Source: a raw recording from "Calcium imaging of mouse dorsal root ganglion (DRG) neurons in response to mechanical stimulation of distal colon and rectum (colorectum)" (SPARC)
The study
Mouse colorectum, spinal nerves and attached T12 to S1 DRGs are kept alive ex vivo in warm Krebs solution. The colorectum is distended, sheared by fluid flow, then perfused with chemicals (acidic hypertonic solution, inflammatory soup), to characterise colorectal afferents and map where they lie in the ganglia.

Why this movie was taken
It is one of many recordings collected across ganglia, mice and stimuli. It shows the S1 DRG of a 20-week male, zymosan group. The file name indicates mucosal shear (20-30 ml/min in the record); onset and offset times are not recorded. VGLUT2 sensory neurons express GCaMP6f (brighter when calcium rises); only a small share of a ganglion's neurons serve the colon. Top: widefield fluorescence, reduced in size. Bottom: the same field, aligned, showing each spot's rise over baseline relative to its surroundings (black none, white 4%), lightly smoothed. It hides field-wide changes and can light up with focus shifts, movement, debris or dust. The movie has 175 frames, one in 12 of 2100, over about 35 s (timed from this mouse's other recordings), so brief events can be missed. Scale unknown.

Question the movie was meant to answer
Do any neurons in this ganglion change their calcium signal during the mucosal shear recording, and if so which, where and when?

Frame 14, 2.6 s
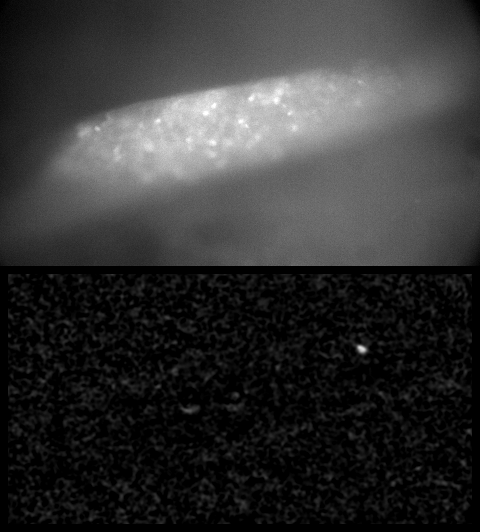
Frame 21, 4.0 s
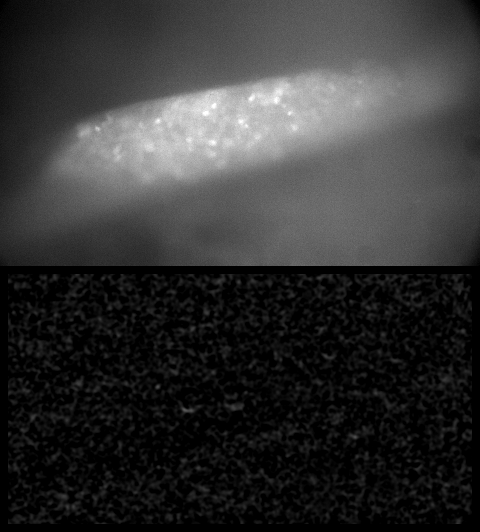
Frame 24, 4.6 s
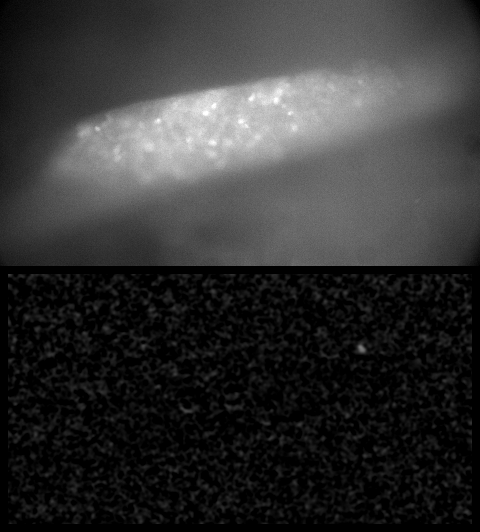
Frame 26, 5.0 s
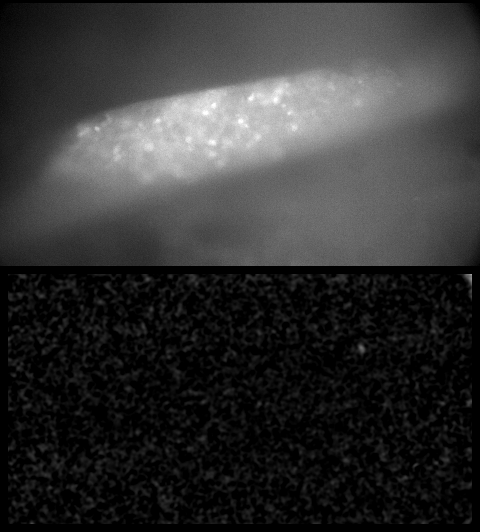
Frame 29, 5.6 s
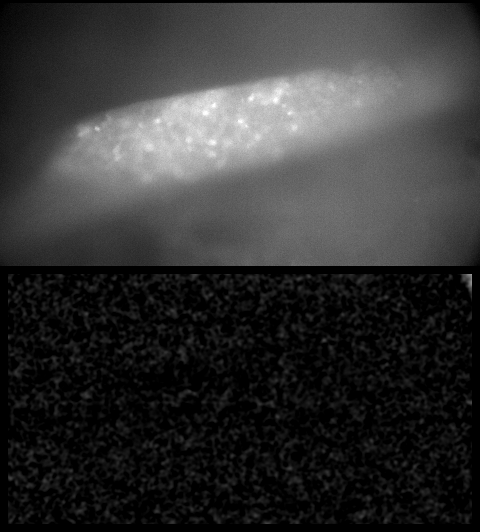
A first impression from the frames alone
One neuron gives a cluster of unequal calcium events, then stays silent for about 26 s. The frames show a compact, filled GCaMP6f rise returning to one fixed place: a brief rise near 1 s, then events at about 1.6-4.0, 4.6-5.4 and 6.3-9.0 s, with unequal peaks and a dip and second climb in the last. Neighbours stay dark. It is known that somatic spikes admit calcium and that GCaMP signals sum during trains. Inference: irregular bursts in one sensory neuron. A mucosal afferent adapting to flow, zymosan-promoted spontaneous bursting, or input from a non-colonic target would all look like this. The earlier notes report no comparable rise here in a probable distension recording, which would fit a shear-selective ending but does not show one.

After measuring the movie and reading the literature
One sensory neuron bursts early, then goes quiet
One small sensory neuron in a mouse sacral ganglion gave about four calcium bursts in the first nine seconds of a gut-flow recording and then stayed quiet, but it did so in only one of the four recordings examined, so nothing ties it to the flow.

The cause of this activity could not be tested: flow times, full-rate frames, a colonic label, a no-flow run and a saline S1 comparison are all missing. What can be shown concerns one cell in one of four movies.

Cell A is a small soma near the end of the S1 ganglion where cell bodies thin out. In the fluorescence panel it rises at 0.8-1.2, 1.6-3.8, 4.6-5.0 and 6.4-8.9 s, with peaks of 3.1, 7.2, 4.4 and 7.1% against noise of 0.42%. Four is a threshold choice; stricter thresholds give five or six. After 9 s there is no clear event. The observation is confirmed.

It behaves like a neuron. The source stays within 0.7 px, keeps its footprint, decays in 0.35-0.52 s and does not follow image shift. None of 805 control positions approaches it; the next strongest is a second cell, B. Display processing did not produce it: the rises are present in the unprocessed, unaligned panel. The deposited stack appears already re-aligned, but that cannot light one soma. Keeping one frame in 12 could hide brief events, merge spikes and alter apparent gaps, so burst shape and the 'silence' are less secure than the activity itself.

What drives it is unsettled. In the other shear movie and two probable distension movies A did not repeat (0 of 3). Full-size copies of its event were recovered in 60 of 60 trials per movie; quarter-size or heavily blurred copies often were not, so weak responses remain possible. Silence in distension fits a mucosal afferent by the published definition. Silence in the other shear run does not support a repeatable shear response. The two shear files are separate in time, since B fires at different times in them.

A is active by 0.8 s, before the first sideways image step at 5.0 s (5.2-5.8 s in the other shear movie). That step might mark flow, or only drift, and the other movie drifts from its start. I give activity unrelated to flow about 0.55 and a shear response about 0.35. Zymosan is untested.

The nearest paper, PMC7991386, describes shear-evoked trains usually below 2 Hz with the same method. S1 holds 8.3% of lumbosacral colorectal afferents, mucosal afferents give brief bursts and DRG neurons in inflamed mice show spontaneous transients. What remains new is one example cell. Its use is as a caution: calling it mucosal from this run would rest on a response that another shear run does not repeat.

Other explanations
1) Mucosal, shear-responsive afferent, adapting or irregular (about 0.35). For: shear recording; 0 of 2 probable distension movies; shear-evoked spikes usually below 2 Hz (PMC7991386); mucosal afferents usually silent at rest with brief bursts (PMC6288476). Against: 0 of 1 other shear movie; active from 0.8 s. 2) Zymosan-promoted spontaneous firing (inside the best explanation; untested, perhaps 0.1). For: treated mouse. Against: one cell, 0 of 3 other movies, no saline S1 comparison. 3) Non-colonic ending or cut/stretched axon (inside the best explanation): cannot be separated; few S1 neurons serve the colon. 4) Focus, motion, dust or debris (<0.04). Against: fixed centroid, no motion correlation, flat ring; debris-like spots at frames 82-90 move across the field. For: small drift and a focus proxy swing exist. 5) Non-neuronal calcium (<0.03): GCaMP6f is limited to the VGLUT2 lineage.

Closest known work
Nearest: PMC7991386 (opened, passages): same group, preparation, indicator and shear stimulus; shear-evoked trains resolved as spikes usually below 2 Hz. Different: programmed stimulus, younger mice. Left as new: only one more example cell, with no repeat in a second shear run. PMC6513768 (opened, passages): 791 L5-S1 colorectal afferents, 8.3% in S1, where muscular-mucosal units were absent; a shear-only S1 unit would be ordinary. PMC6288476 (opened, passages): mucosal afferents generally silent at rest, brief bursts to stroking. PMC11017743 (opened, passages): spontaneous calcium transients in L4 DRG neurons of inflamed mice in vivo with GCaMP6s, checked by lidocaine; no such block here. PMC12140901 (abstract only): clustered firing of adjacent neurons in an injured ganglion; here a single cell fires.

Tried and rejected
Lyr1 and Lyr2 shear as one run at two focal planes (the rig can do this): rejected, since cell B fires at frames 68-89 in one and 90-121 in the other. A below detection in the other movies: rejected at full size in 60 of 60 trials each, not rejected for quarter-size or strongly blurred copies. My earlier 0.65x test ignored defocus and is superseded. Undetrended correlations of A with the distension movies (0.39, 0.35) looked like a repeat but vanish after detrending (-0.03, -0.03); a slow fall of about 1% remains there. The largest template match within a few px of A in the other shear movie is 0.49 of event 3 at frame 136, 2-3 px off A, with negative matches to -0.43, so noise-sized. A single 1.6% value at its last frame cannot be judged. Cell B as a flow marker: its onsets (about 13.5 and 18 s) differ between runs; its apparent rise in the Lyr2 distension movie lies amid motion rings and is not trusted. Step counting as spike counting: invalid at one frame in 12.

